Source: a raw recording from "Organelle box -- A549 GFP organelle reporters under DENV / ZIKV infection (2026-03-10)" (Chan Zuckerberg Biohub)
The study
Live human A549 lung adenocarcinoma cells, each well carrying one GFP-tagged organelle marker (NPM1, H2BC21, ACTB, SLC3A2 or G3BP1), were imaged in 3D every 6 h on a spinning-disk confocal. There were two uninfected wells, one Dengue-infected and one Zika-infected well per marker. The collection allows a marker to be compared with and without infection.

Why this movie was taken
It is one field of uninfected control well A5; no virus was added. Left: GFP-tagged G3BP1, a stress-granule marker, as a maximum projection that may not span the whole cell depth, shown with gamma 0.7; the brightest parts can saturate. Right: label-free phase of the same field, one plane, reconstructed from brightfield. Scale 0.353 µm per pixel. Only 4 frames, at 0, 6, 12 and 18 h after the first; in the infected wells filming began a few hours after virus addition, dose not given. Cells can move, divide or detach unseen between frames. Bleaching, drift and focus are uncorrected. Fields of one well may overlap and are not independent replicates. The field was not chosen for what it shows.

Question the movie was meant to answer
Without virus, how is G3BP1-GFP distributed within the cells, and do its distribution, its brightness or the cells' number and shape change over 18 h?

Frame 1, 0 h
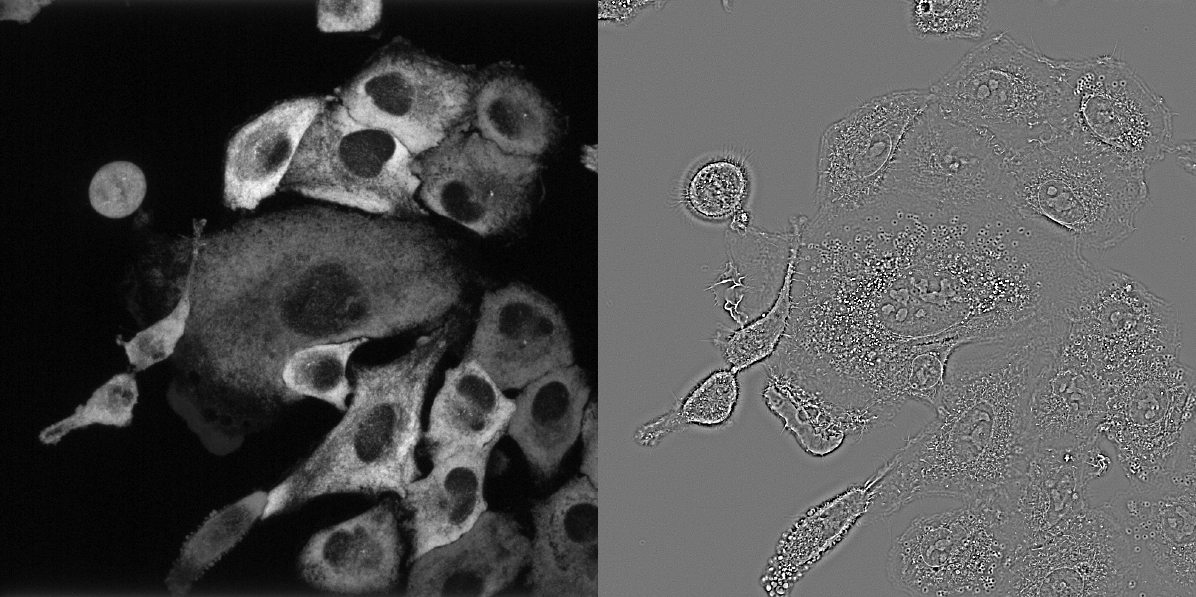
G3BP1 is a cytoplasmic RNA-binding protein that, in unstressed cells, stays dispersed. In other work, when stress halts translation initiation and ribosomes run off their mRNAs, the exposed RNA drives G3BP1 to condense into stress granules. Dengue and Zika viruses are known to interfere with this response, so these uninfected A549 cells set the baseline for distribution, brightness and cell behaviour.

At this point the cells look largely unstressed: G3BP1-GFP fills the cytoplasm with a fine mottled texture and is mostly kept out of the nuclei, which stand out as dark ovals. A few cells hold tiny bright specks, too few and small to call a stress-granule response. Expression or cell thickness varies, since compact cells are brighter than their spread neighbours.

The population is mixed. Flattened epithelial cells form loose islands around one giant cell, whose large nucleus and several nucleolus-like bodies in phase suggest polyploidy. Its dimness probably reflects thinness as much as low protein. One cell has rounded up, and G3BP1 fills it with no clear nuclear void; mitosis, after nuclear envelope breakdown, would explain this, but so might detachment or dying. Two small neighbouring cells joined at a narrow contact could be recent daughters, though no division was seen.

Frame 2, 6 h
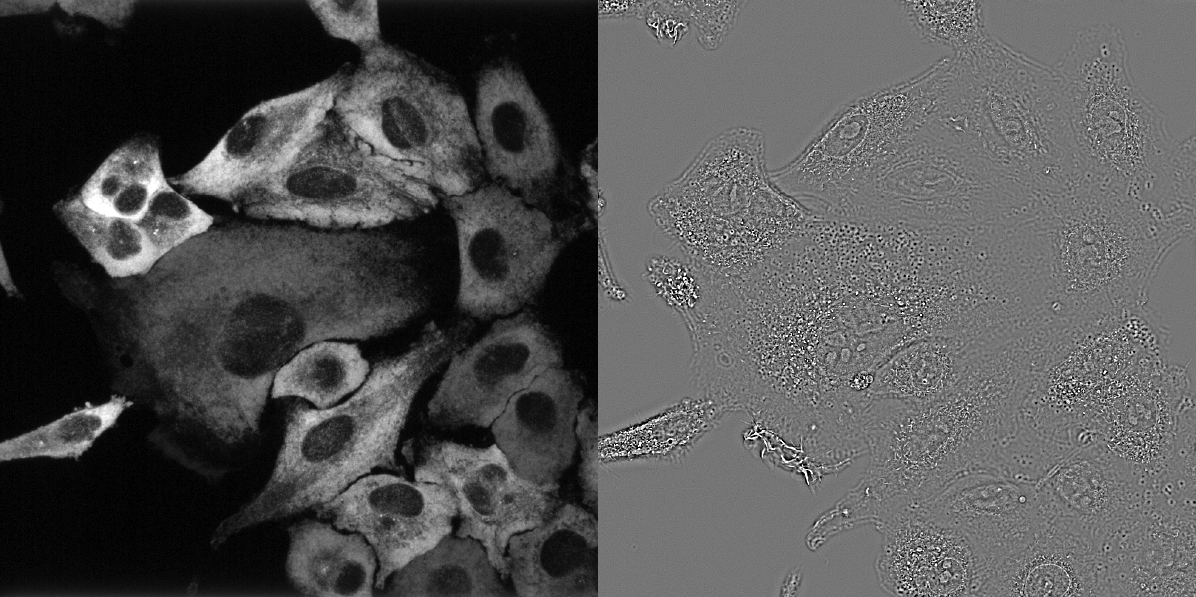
The uninfected population keeps crawling, spreading and probably dividing, while G3BP1 stays diffuse in the cytoplasm and largely out of the nuclei, so translation is probably not being shut down widely. The rounded cell is gone, and close to its place lies a bright, flattened cluster with at least four nuclear voids, apparently shared between two cells. This favours mitosis for the earlier rounding: G3BP1 would be excluded again once nuclear envelopes reformed. The extra, unequal voids suggest multinucleated or missegregated daughters, but six unseen hours also allow the small pair to have migrated in, so the lineage is unproven.

The cluster holds a few bright perinuclear specks. They could be small G3BP1 condensates, but they are sparse and confined to a few cells.

The giant cell's nucleus has shifted about 24 µm toward the island's free side, past a small neighbour whose nucleus barely moved, suggesting migration or nuclear repositioning. The cells bordering the giant on its other side have spread, with fringed margins. Overall brightness shows no clear trend over this interval.

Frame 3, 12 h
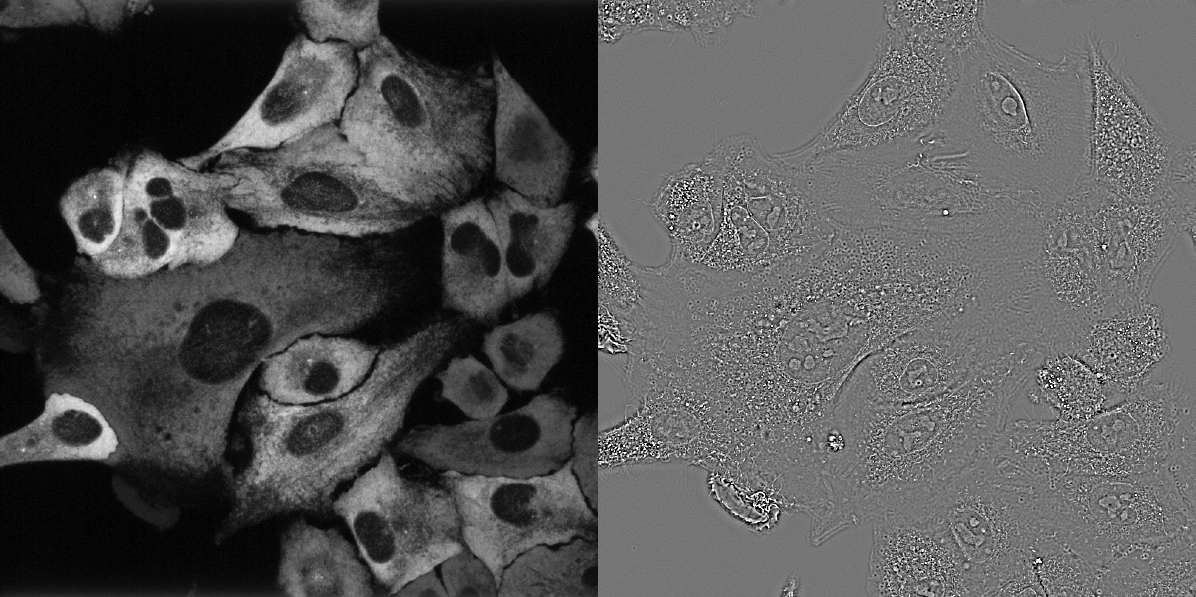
The uninfected cells keep G3BP1 diffuse in the cytoplasm and out of most nuclei, so at 12 h there is still no sign of a population-wide stress-granule response. Perinuclear specks stay few and small. One is clear in the small cell beside the giant, which held a fainter speck at 0 h but no obvious one at 6 h, so these bodies may come and go.

The cells are probably still dividing. Where one cell with a single nucleus lay on the island's right flank, two facing, lobed nuclei now lie side by side, as expected of new daughters. Just below, two small compact cells with poorly defined nuclear voids lie beside a larger cell where there had been only two cells; the gain of a cell favours division over contraction, though an unseen arrival is possible. Above the facing pair, one cell has contracted and its nuclear void has blurred. It may be entering mitosis, but thickening alone could overlay cytoplasm on the nucleus.

The bright cluster has changed from two nuclear voids in each cell to one single-void cell beside a region with four unequal voids. In phase these four group into two outlined nuclei, so they are probably lobes, in either one binucleate cell or two tightly apposed cells. Faulty mitosis or cytokinesis could produce this, as could overlap or fusion.

The giant cell's nucleus has moved about 13 µm further toward the free side, and its margin and ruffled edge reach further that way too, which favours migration over nuclear repositioning alone. The elongated cell at its free margin has broadened against it.

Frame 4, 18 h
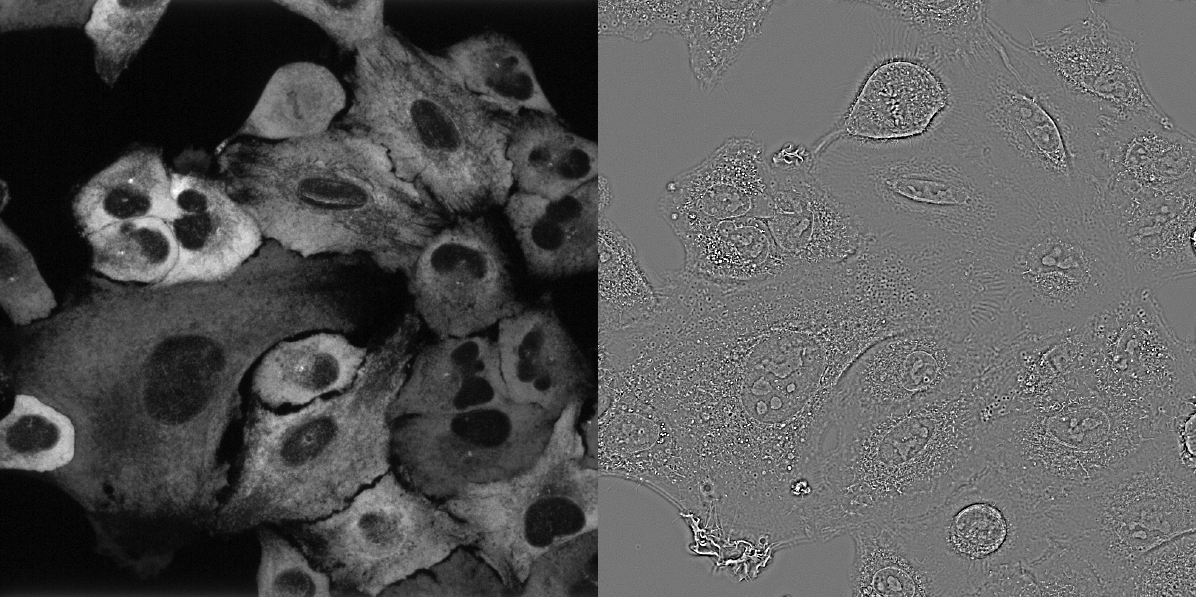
By 18 h uninfected cells are clearly dividing. The tapered cell at the top of the island has rounded up, leaving a thin tail where it was spread. Its nuclear void is replaced by a narrow bar excluding G3BP1, matched by a bar in phase: a metaphase plate, with G3BP1 filling the opened cell but kept off packed chromosomes. This supports mitosis for the 0 h rounding. Where one contracted cell with a blurred nucleus lay on the upper right at 12 h, two cells with sharp, lobed voids now lie, probably its daughters, though one could have crawled in. The two compact cells on the right have flattened, with lobed nuclei, as expected of daughters re-spreading. Near the bottom of the island, the nuclear void of a spread cell has blurred under a sharp round outline in phase; it may be starting mitosis, or a rounded cell may lie over it.

The bright cluster now resolves into three cells, one with two voids, so the region of four voids at 12 h probably held two closely apposed cells.

A spread cell's nucleus has narrowed, with a G3BP1-bright line along it, probably cytoplasm in an envelope fold. The giant's nucleus has advanced another 20 µm the same way, behind a ruffled margin that has also moved on.

G3BP1 remains diffuse, with sparse perinuclear specks, most evident in the giant's small neighbour; no widespread stress-granule response appears in any of the four frames. Around the nuclei of several spread cells it is dimmer than at 0 h, probably in part because these cells have thinned.

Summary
G3BP1 is an RNA-binding protein that, in other work, condenses into stress granules when translation initiation stalls and mRNAs lose their ribosomes. In these uninfected A549 cells it stayed spread through the cytoplasm and largely out of interphase nuclei from 0 to 18 h, so the cells were probably not under broad translational arrest. The cells instead moved, spread and divided. A rounded cell at 0 h was gone by 6 h, when a bright multi-void cluster lay near its place. Facing, lobed nuclei and a pair of compact cells at 12 h looked like new daughters, and the compact cells had flattened by 18 h. A contracted cell with a blurred nucleus at 12 h was replaced by two cells with lobed nuclei at 18 h. Also at 18 h one rounded cell held a metaphase-like plate, with G3BP1 filling the cell around the chromosomes. This is the only division stage seen directly; the other pairs and lineages are inferred across six-hour gaps. The giant cell's nucleus advanced in every interval toward the island's free side, about 56 µm in all.

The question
The movie answers partly. All four frames clearly show G3BP1-GFP diffuse in the cytoplasm and low in interphase nuclei, with only sparse perinuclear specks. Counts of bright foci show no lasting rise, whereas one Zika and one Dengue field of the same dataset gain many discrete cytoplasmic foci in some cells; brief granules between frames would still be missed. Distribution changes mainly with mitosis, as at 18 h. Brightness differs strongly between cells and declines modestly: the mean over cell-covered area falls by about a tenth and the brightest regions by about a fifth, with similar declines in two other uninfected fields. Spread cells dim while a compact neighbour does not, so thinning probably contributes; bleaching and focus are not excluded. Shape changes clearly through spreading, rounding and migration. Visible cells, including those cut by the edges, rise from 23 to 27–29, but migration across the edges contributes, so this is not a growth rate. One field cannot represent the well.

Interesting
1. Lobed or multiple nuclear voids recur in the bright cluster (6–18 h) and right-hand cells (12–18 h), and a few lobed nuclei are present at 0 h. They could reflect missegregation, failed cytokinesis or normal nuclear reassembly after mitosis. Irregular nuclei are fairly certain; the cause is not. Filming every few minutes with H2B and membrane markers would distinguish these.

2. The giant cell's large nucleus (about 650–780 µm²) moved progressively, and a ruffled margin advanced ahead of it, while its small neighbour stayed nearly still, arguing against stage drift. A probably polyploid cell may remain motile without dividing. Movement is well supported, ploidy less so. DNA-content measurement or chromosome FISH, with continuous tracking, would test this.

3. Perinuclear G3BP1 specks recur in a few cells; in the giant's small neighbour one is faint at 0 h, not evident at 6 h and clear at 12 and 18 h. They could be small stress granules, other RNA bodies or tag aggregates. Their presence is moderately certain, their identity unknown. Co-staining for TIA1, poly(A) RNA and DCP1, plus cycloheximide to dissolve true stress granules, would help, with arsenite as a positive control.

